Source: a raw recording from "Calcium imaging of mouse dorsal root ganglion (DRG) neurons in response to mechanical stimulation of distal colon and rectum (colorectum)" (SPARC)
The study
The authors remove mouse colorectum with its spinal nerves and DRGs, keep them connected in warm Krebs solution, stimulate the colorectum mechanically and then chemically, and record which DRG neurons respond and in which ganglia.

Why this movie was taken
It is one of many recordings, collected to characterise colorectal sensory neurons and map their location across ganglia. This is the L1 ganglion of mouse 20200515 (male, 23.8 weeks, saline group). VGLUT2 sensory neurons express GCaMP6f (brighter when calcium rises); widefield. The stimulus, read from the file name, is probably graded colorectal distension (15 to 60 mmHg); onset times are not recorded. Only a small share of the neurons serve the colon. Top panel: fluorescence as deposited, reduced in size. Bottom panel: same field, aligned, each spot's rise over baseline relative to its surroundings (black none, white 5%), lightly smoothed; it hides field-wide changes, and movement, focus shifts or debris can light it up. 175 frames, 0 to 34.8 s, one kept in 12, so brief events can be missed. Scale not recorded.

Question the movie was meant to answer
Do any neurons in this ganglion change their calcium signal during the recording, and if so which, when and for how long?

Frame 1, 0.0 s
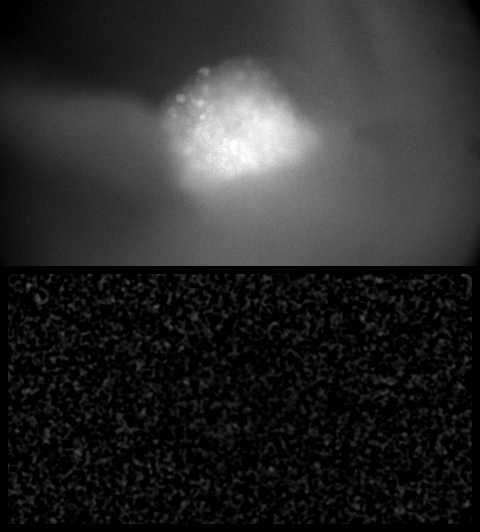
The L1 dorsal root ganglion is at rest, as far as this first frame can tell. It is a compact mass of sensory cell bodies, with single round somata distinct along the margin nearest a broad, dim band that is probably its nerve or root. Elsewhere, light from overlapping and deeper VGLUT2 neurons blurs together in widefield.

Each neuron is pseudounipolar: one axon branch runs to the periphery, the other to the spinal cord. From other work, L1 houses part of the splanchnic supply to the mouse colon, alongside many more neurons serving skin, muscle and other viscera. Distension should stretch colonic endings and open mechanically gated channels. The resulting spikes travel to the ganglion and can invade the soma, where voltage-gated calcium channels open and GCaMP6f brightens. Graded pressure, if that is the stimulus here, would test which somata respond and at what threshold.

No soma stands out now: the relative-rise map carries only faint mottling, similar on and off the ganglion, as expected of noise. The steady brightness of the marginal cells therefore says little about firing; it could reflect more indicator, higher resting calcium or better focus. A response should be a soma-sized rise that stays in place over several frames.

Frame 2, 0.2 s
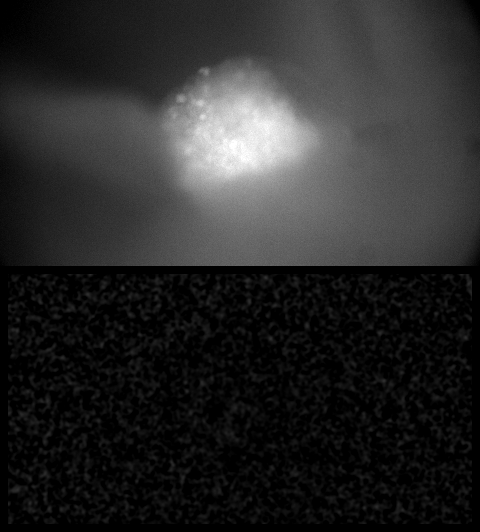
The ganglion's neurons did not visibly change their calcium over these 0.2 s. The bright somata along the nerve-side margin keep the same positions and brightness, and the faint mottling in the relative-rise map has rearranged rather than persisted, again on and off the ganglion alike. Signal that reshuffles this way is what noise does; a soma loaded with calcium should hold its place. In DRG somata of a closely related colorectal preparation, a single spike usually lifts GCaMP6f by more than 3%, and the signal takes 1 to 2 s to return to baseline [PMC6513768].

The quiet fits sensory neurons without ongoing firing, as expected if the colon is not yet being distended, but the stimulus onset is unknown. It does not prove silence: light from overlying cells dilutes each soma's signal in widefield, and deeper cells are blurred. So far this pair of frames serves mainly as a measure of the flicker any real response must exceed.

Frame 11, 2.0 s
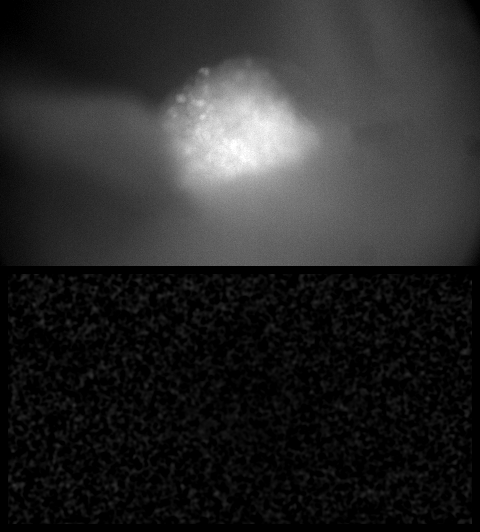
The ganglion's neurons stay largely quiet through the first two seconds, and none of the distinct marginal cells brightens. One faint exception lies in the interior toward the nerve-side corner, away from those cells: a spot there rises to roughly 0.6% over its surroundings near 0.6 s, is gone by 1.2 s and is just returning at 2.0 s. If real, it could be one or a few spikes in a neuron whose light is diluted by overlying cells. Its first appearance is no stronger than some noise, so I would not call it a response yet.

A neuron firing a sustained train, as stretch-sensitive colonic afferents can do in other recordings, should have stayed lit across several frames, since GCaMP6f takes 1 to 2 s to recover in DRG somata [PMC6513768]. Either distension has not begun, or it has not recruited such a neuron in view.

The mottling is, if anything, weaker over the ganglion than around it, as photon noise would be where tissue is brightest. Even a modest rise in a well-focused soma should therefore stand out.

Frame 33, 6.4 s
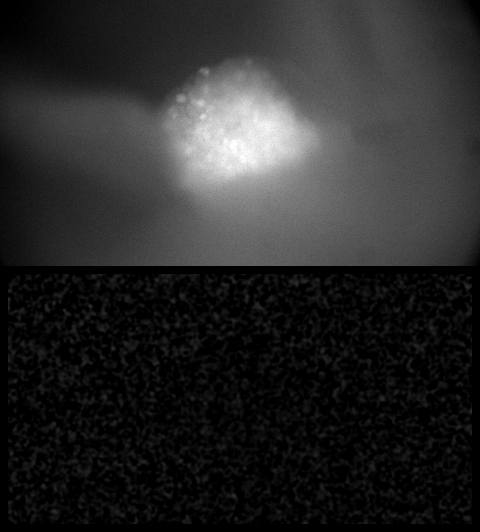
One neuron in the interior, near the ganglion's nerve-side corner, is probably active in brief, weak bouts. Its spot brightens at the same place from 2.0 to 3.0 s, peaking near 1% over its surroundings at 2.4 s, then again around 3.6 to 4.0 s and more faintly near 6.0 s. The raw fluorescence rises and falls with it, while the ganglion stays still and sharp, so movement is an unlikely cause. Each bout lasts about a second or less, short enough for one spike or a few, given that GCaMP6f in DRG somata usually recovers in 1 to 2 s [PMC6513768]. Light from overlying cells could make larger transients look this small.

The other neurons show no visible response. The distinct marginal somata keep their brightness, and the ganglion as a whole is equally bright in the raw fluorescence, so there is no shared rise of the kind the map would hide.

In other recordings many colonic afferents are silent or nearly so until the gut wall is stretched. One cell flickering among many quiet ones could be low-rate spontaneous firing, or an early effect of a stimulus whose onset is not known.

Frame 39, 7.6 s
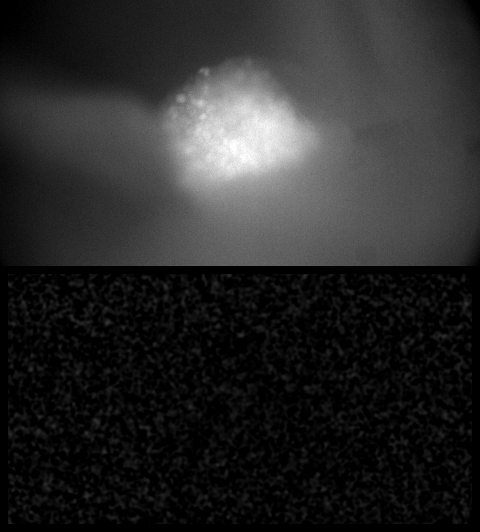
The ganglion's neurons are visibly quiet through 7.6 s. No soma, marginal or interior, brightens and holds its place from one sampled frame to the next; the neuron near the nerve-side corner, which flickered earlier, has dropped back into the mottling, and the ganglion's raw fluorescence is essentially unchanged.

With samples about 0.2 s apart, a burst strong enough to load a well-focused soma with calcium should have lit the same spot in at least two or three successive frames, given how slowly GCaMP6f fades. So the visible neurons probably fired no such burst in this interval, though activity in deep, blurred cells could still be missed. The silence of the corner neuron shows that its activity is intermittent rather than a steady discharge. It does not reveal whether the colon is still undistended or is stretched without recruiting a visible L1 neuron.

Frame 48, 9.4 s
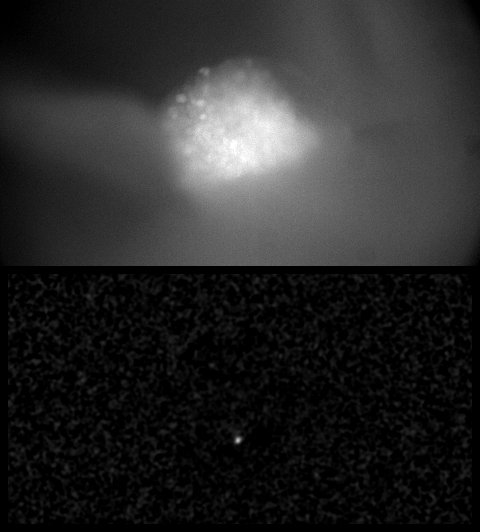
One neuron in the ganglion has begun to respond. A soma-sized spot at the ganglion's edge, well away from the cluster of distinct cells by the nerve, is just emerging at 8.4 s, clear by 8.8 s and brightest at 9.4 s, when it has gained several percent relative to its surroundings. It stays in place and strengthens, unlike the noise, and the raw fluorescence rises with it. No comparable change lines the rest of the ganglion's edge, so tissue movement is an unlikely cause.

A single spike should lift GCaMP6f quickly, within about 0.2 s in a related DRG preparation, and then let it fade [PMC6513768]. This smooth climb over about 1 s instead suggests repeated spikes, each adding calcium through voltage-gated channels faster than pumps and buffers remove it. Rising pressure stretching a colonic ending could drive such a train, but spontaneous firing could too, and the stimulus onset is unknown. The neighbours remain quiet, fitting either sparse colonic innervation or activity in just one cell.

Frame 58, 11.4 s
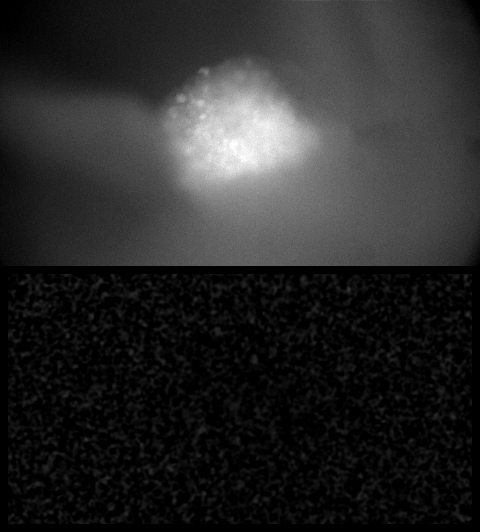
The responding neuron has nearly finished its calcium transient. Its soma stays bright until about 10.0 s, peaking near 9.8 s, then dims steadily in place; it is still visible at 11.0 s and down to about a fifth of its peak by 11.4 s. The whole event lasts about 3 s, with a plateau of roughly 0.6 s between the climb and a fade of about 1.4 s.

That shape supports a brief spike train: firing probably kept calcium entry roughly matched to removal until about 10 s, then stopped or slowed sharply. The fade matches the 1 to 2 s that GCaMP6f usually takes to recover in DRG somata [PMC6513768], so little further firing is needed to explain it. Membrane pumps, uptake into internal stores and release from buffers would clear the calcium.

If this is a colonic afferent, it may have adapted quickly to stretch or been driven by a brief contraction or pressure change; spontaneous firing remains possible. The only other sign of activity is a weak rise of the neuron near the nerve-side corner at 11.2 to 11.4 s, so nothing here suggests wide recruitment.

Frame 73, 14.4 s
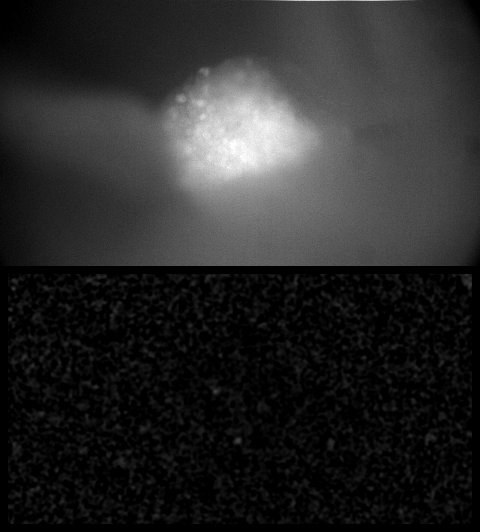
The edge neuron is active again before its first transient has fully cleared, more weakly this time. Its soma, in the same place, rises briefly at 12.0 to 12.4 s, sags, then climbs to about half its earlier peak by 13.0 s and stays there until 14.2 s. A small step followed by a lower plateau suggests sparse or irregular spikes, with calcium entry only just keeping pace with removal. A single isolated burst is now unlikely; the cell may have an irregular ongoing discharge or respond to small pressure changes.

A second neuron, deeper in the ganglion and just inward from the distinct marginal cells, is probably starting to fire. Its spot rises faintly at 12.2 to 12.4 s, more clearly at 13.0 to 13.4 s, and again at 14.2 to 14.4 s, always in the same place. Small rises about 1 s apart, each partly decaying before the next, would suit single spikes or short clusters at a low rate.

The neuron near the nerve-side corner also brightens weakly at 13.8 to 14.4 s. The ganglion does not shift or defocus measurably, so these are unlikely to be movement.

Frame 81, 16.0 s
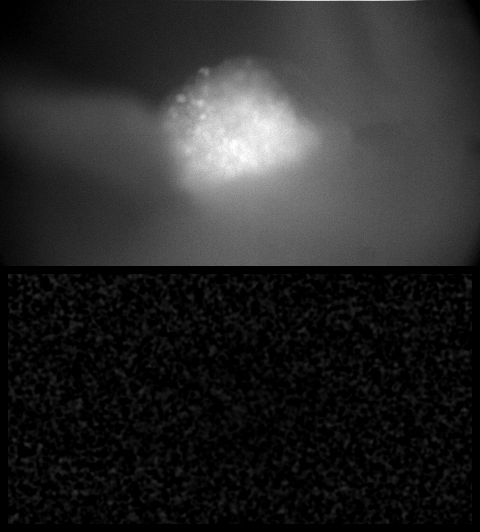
The deeper neuron, just inward from the marginal cells, keeps firing weakly while the edge cell's second event ends. After 14.4 s the deeper spot dims by 14.8 s, brightens again to about 1% over its surroundings at 15.2 to 15.4 s, and has largely faded by 16.0 s, without leaving its place. This continues its run of small rises roughly a second apart, as a low-rate discharge would give, each spike or short cluster adding a little calcium before the last was cleared. Out-of-focus light from overlying cells could also make larger transients look small.

The edge cell is faint at 14.6 s and indistinguishable from noise by 15.2 s, so its calcium entry has probably slowed or stopped. The neuron near the nerve-side corner makes another slight rise around 15.0 to 15.2 s.

Cells active close together in time could share a stimulus such as distension, but their differing time courses equally fit independent firing. The distinct marginal cells show no response.

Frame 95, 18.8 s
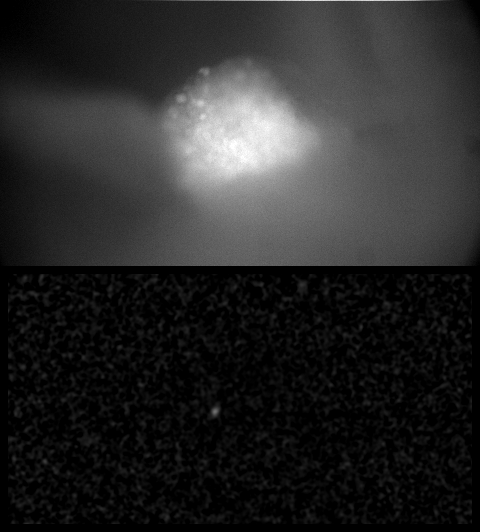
Activity is now concentrated in the ganglion's interior, where three neurons raise their calcium in overlapping turns. The one just inward from the distinct marginal cells is the same deeper cell that was firing weakly before. It jumps by over 2% in the raw fluorescence within about 0.2 s at 16.4 s, begins to decay, peaks again around 17.2 s and fades after 17.6 s. A fast rise followed by a slower fall is what a spike or tight burst gives, so this cell's earlier ripple was probably also low-rate spiking. The neuron near the nerve-side corner, intermittently active from the start, is weakly lit from 16.8 to 18.2 s. A third, between them, emerges at about 17.8 s and is still climbing smoothly at 18.8 s, to roughly 2% over its surroundings.

Each holds its own place, so this is not one cell drifting, and their staggered timing argues against a single tissue movement.

Because two of the three were already active, this is not simply recruitment in order of threshold. Rapidly adapting endings, a contraction passing successive receptive fields, or independent spontaneous firing would all fit. The earlier edge cell stays quiet.

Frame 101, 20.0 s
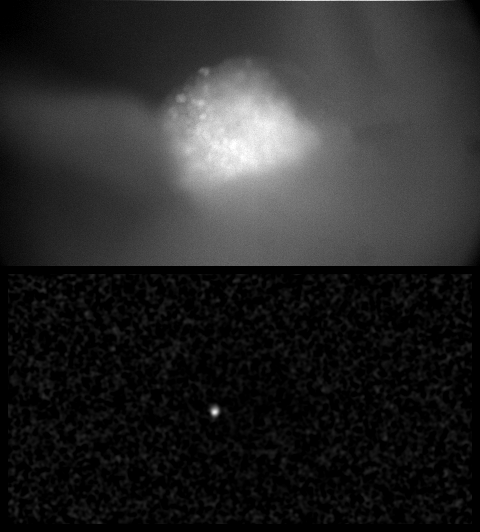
The third interior neuron is now loading its soma with calcium steeply, giving one of the strongest responses so far. Its spot rises only slightly from 18.8 to 19.2 s, then climbs in every sampled frame to 20.0 s, from roughly 2% to nearly 5% over its surroundings at its centre, close to the top of the map's scale. It becomes rounder without leaving its place, and the marginal cells stay equally sharp, so a focus change is unlikely.

A rise already lasting over 2 s and steepening partway points to a spike train that probably speeds up, so that calcium entry through voltage-gated channels outruns clearance. Calcium released from internal stores could add to it. A colonic ending under increasing stretch would drive such a train, but so could a contraction or a spontaneous burst.

The two earlier interior cells and the edge cell are not visibly active. A very faint, patchy signal at the outermost bright marginal somata is too close to noise to call. This looks like one neuron's discharge rather than broad recruitment.

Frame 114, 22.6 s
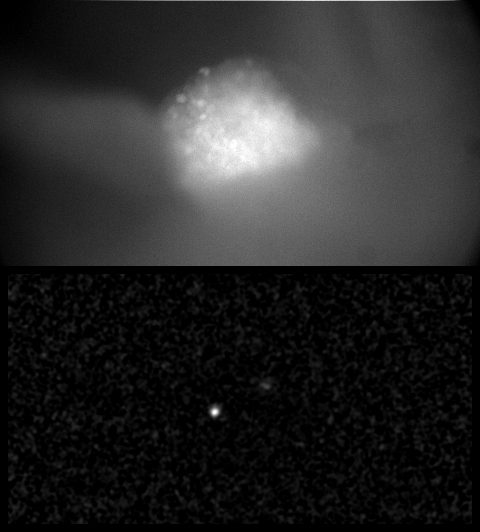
The third interior neuron has moved from a climbing response to a sustained one. Its soma brightens further to about 21 s, when the raw fluorescence is up by about 7%, then eases only slightly and stays lit through 22.6 s, nearly 5 s after it first appeared and longer than any earlier event. GCaMP6f should fade within 1 to 2 s if spiking stopped [PMC6513768], so the cell is probably still firing, with calcium entry roughly balancing extrusion and uptake.

A second source farther across the ganglion joins in: a broad, dim spot appears at 20.6 s, is clearer by 21.6 s, and persists. Its diffuse look suggests a deeper soma blurred by tissue, or several cells. The neuron near the nerve-side corner makes another brief, weak rise from 20.4 to 21.4 s, in keeping with its intermittent firing.

Overlapping, sustained activity could come from afferents held under stretch. However, in other mouse recordings splanchnic muscular afferents are few and adapt faster to maintained distension than pelvic ones [PMC6288476], so a tonic stretch response would not be the expected pattern for L1. Independent discharge remains possible.

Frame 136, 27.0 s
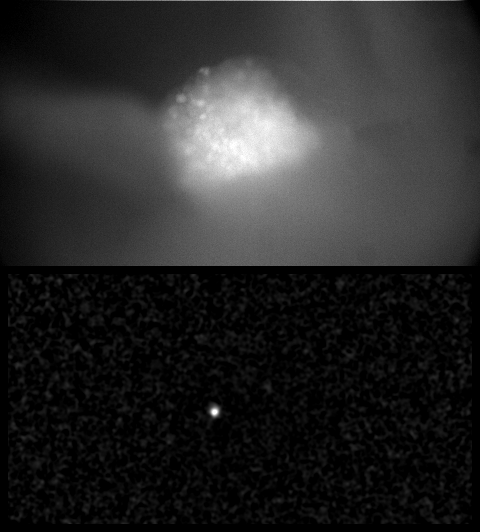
The third interior neuron keeps its soma loaded with calcium and shows no lasting adaptation. It dips around 23.2 to 23.6 s, recovers by 24.2 s and then settles slightly above its earlier level in the raw fluorescence to 27.0 s, more than 9 s after it appeared. Slow clearance or mitochondrial calcium release could prolong a signal, but renewed brightening is better explained by continued spiking, probably with a brief drop in rate.

The diffuse second source peaks near 22.8 s, declines slowly and is down to about half at 27.0 s. If it is one deep neuron, its firing probably slowed gradually. A shared stimulus could produce these two courses through slow and faster adaptation, but so could independent discharge, so their overlap is weak evidence for maintained distension.

At least one of the outermost bright marginal somata now has a weak but lasting signal. It steps up around 22.8 to 23.2 s and stays about 0.5 to 0.9% above its surroundings to 27.0 s. Other equally sharp marginal cells do not change with it, so tissue movement is less likely than a modest, persistent rise in calcium, though a local focus change remains possible.

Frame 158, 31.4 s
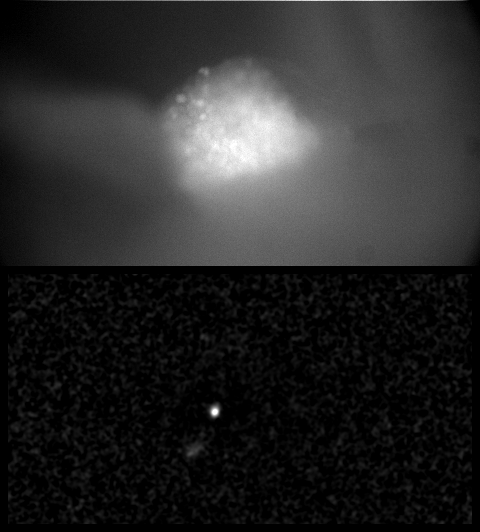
The third interior neuron is still holding its calcium up, now more than 13 s after it first appeared, so it is probably still firing. Its soma stays bright in every sampled frame, with the raw fluorescence up by about 8% and no renewed dip like the one near 23.4 s. A tonic stretch afferent under held pressure could fire this way, but splanchnic colonic afferents usually adapt faster than pelvic ones [PMC6288476], and a spontaneously active cell would look the same. The diffuse second source fades out by about 29 s.

A new source appears at the ganglion's edge, near the nerve-side corner. It is just detectable at 30.6 s and close to full strength by 31.0 to 31.4 s, so the rise took about half a second, as a burst of spikes would produce. It is broad, dim and elongated, so it may be a blurred deeper soma, more than one cell, or slight tissue movement at the edge; its persistence will help decide. The neighbouring corner neuron shows one of its weak rises at about 29.4 to 30.8 s, just before.

The weak signal at the outermost marginal somata never goes away in this interval; it strengthens to about 1% near 29 to 30 s and eases to about 0.7% by 31.4 s. A persistent low-rate discharge fits better than repeated small movements.

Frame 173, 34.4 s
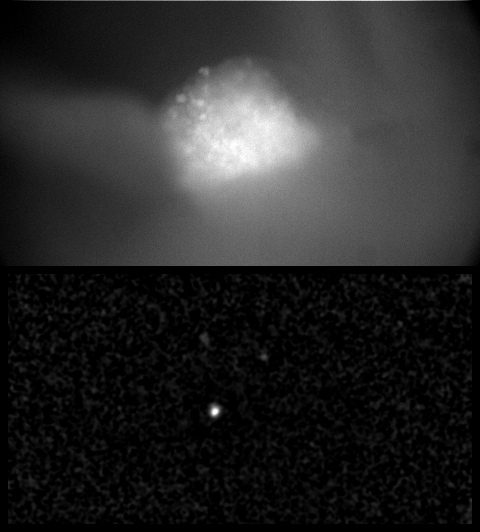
The third interior neuron is still holding its calcium high more than 16 s after it first appeared, so this cell is probably still firing. Its soma stays bright in every sampled frame; the raw fluorescence eases only a little, from about 8.5% near 31 s to just under 8%, so firing may have slowed slightly but has not stopped.

The edge source was a short event: it holds a plateau to about 32.6 s, falls through 33.0 s and is nearly gone by 33.4 s, about 2.8 s in all. Staying in place that long favours a brief burst over a momentary jolt. It looks uneven and partly two-lobed, but both lobes rise and fall together, so one irregularly blurred cell, or two cells driven at the same time, are the likelier readings.

The weak signal at the outermost marginal somata continues without a break and rises to about 1% by 34.0 to 34.4 s, which fits persistent low-rate firing.

Another small spot, toward the ganglion's far margin, emerges at 34.0 s and strengthens in place through 34.4 s, with the raw fluorescence up by over 2% within about 0.4 s. Such a fast rise suits a spike or short burst in one more neuron.

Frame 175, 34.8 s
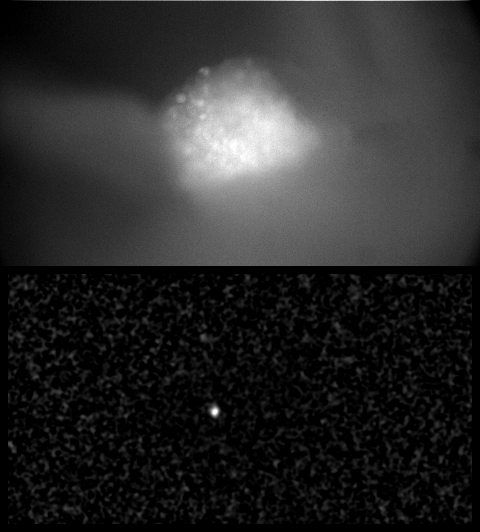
The third interior neuron ends the recording with its calcium still high, about 17 s after its rise began. Its soma stays bright through the last sampled frame, so it probably has not stopped firing, and its full response duration and recovery cannot be measured here.

The spot toward the far margin is still clear at 34.6 s and fading at 34.8 s. A fast rise followed by a fall within about half a second suits a single spike or a short burst. The weak signal at the outermost marginal somata persists to the end; stronger mottling in the final frame makes its last value unreliable.

Over the whole movie, the ganglion shows sparse activity: one sustained responder, a strong transient at the edge that partly recurred, one interior neuron firing at a low rate, another flickering weakly on and off from the first seconds, and several dimmer sources. Such different time courses could reflect afferents with different thresholds and adaptation, or independent firing. Without stimulus timing, none can be assigned to the colon.

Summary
Each sensory neuron in the L1 ganglion carries spikes from a peripheral tissue toward the spinal cord. Spikes that invade its soma can open calcium channels, and GCaMP6f then brightens. The ganglion was quiet at first except for one interior neuron near the nerve-side corner, which probably flickered on and off from about 2 s to about 31 s. An edge neuron rose from 8.4 s, peaked near 9.8 s, fell to about a fifth by 11.4 s, then had a weaker second event from 12.0 to about 15 s. A deeper neuron made small rises about 1 s apart from 12.4 s, ending with its strongest at 17.2 s. A third interior neuron emerged at about 17.8 s, climbed to 21 s and stayed high to 34.8 s, so it probably kept firing. A diffuse source, perhaps a deep soma, was active from 20.6 to about 28 s; a second edge source followed from 30.6 to 33.4 s. A marginal soma carried a weak, lasting rise from about 23 s, and a spot near the far margin flashed at 34.0 to 34.8 s. Most visible neurons stayed quiet.

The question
Yes, a few neurons change their calcium signal. The clearest is the third interior neuron, from about 17.8 s to the end, about 17 s; compare 16.0 s (absent) with 22.6 and 34.8 s (bright, same place). Next is the edge neuron, 8.4 to 15 s in two events, clearest at 9.8 s. The deeper neuron (12.4 to 18 s), the diffuse source (20.6 to 28 s) and the second edge source (30.6 to 33.4 s) are likely responses; the corner neuron's repeated flickers, the marginal rise and the last-second flash are weaker. The movie answers partly: it shows which cells and when, but sampling and blur limit counts and amplitudes, and the longest response is cut off. It cannot show that distension caused any of them. Several of the same spots (third interior, corner, deeper, diffuse, second edge source) also light up in a recording of this ganglion labelled mucosal shear, which favours ongoing or non-specific activity for at least some.

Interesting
1. The sustained neuron shows no lasting decline: its raw fluorescence is up about 7% at 21 s, 8 to 9% near 30 s and just under 8% at the end, with one brief dip near 23.4 s. In related work distension came in steps of about 5 s [PMC6513768], and L6 and S1 distension recordings in this dataset shift in pulses of about 5 s. This cell shows no such pattern, and splanchnic muscular afferents adapt faster than pelvic ones [PMC6288476]. A spontaneously active cell therefore seems at least as likely as a tonic stretch afferent. Synchronised pressure records, repeated distensions and cutting its nerve would test this.

2. The diffuse source switches on at 20.6 s here and at about 21 s in another distension recording of the same ganglion, but near 26 s under shear. If recordings start at a fixed time before the stimulus, this could be a pressure-locked response. My confidence is low: two recordings can coincide by chance, and the signal is only about 1%. More distension repeats with pressure logged would settle it.

3. The sustained neuron's signal has a dim shoulder on one side, visible from about 22.4 s to the end. It could be a neighbouring neuron, its initial axon or scattered light. Coupling between neurons and the satellite glia around neighbouring neurons is reported in mouse DRG, in none of the neurons at 3 months and 3 to 23% at 8 to 24 months [PMC9916822]; at about 5 months this mouse lies between, so coupling is only a guess. Confocal imaging, then gap-junction block, would separate these.

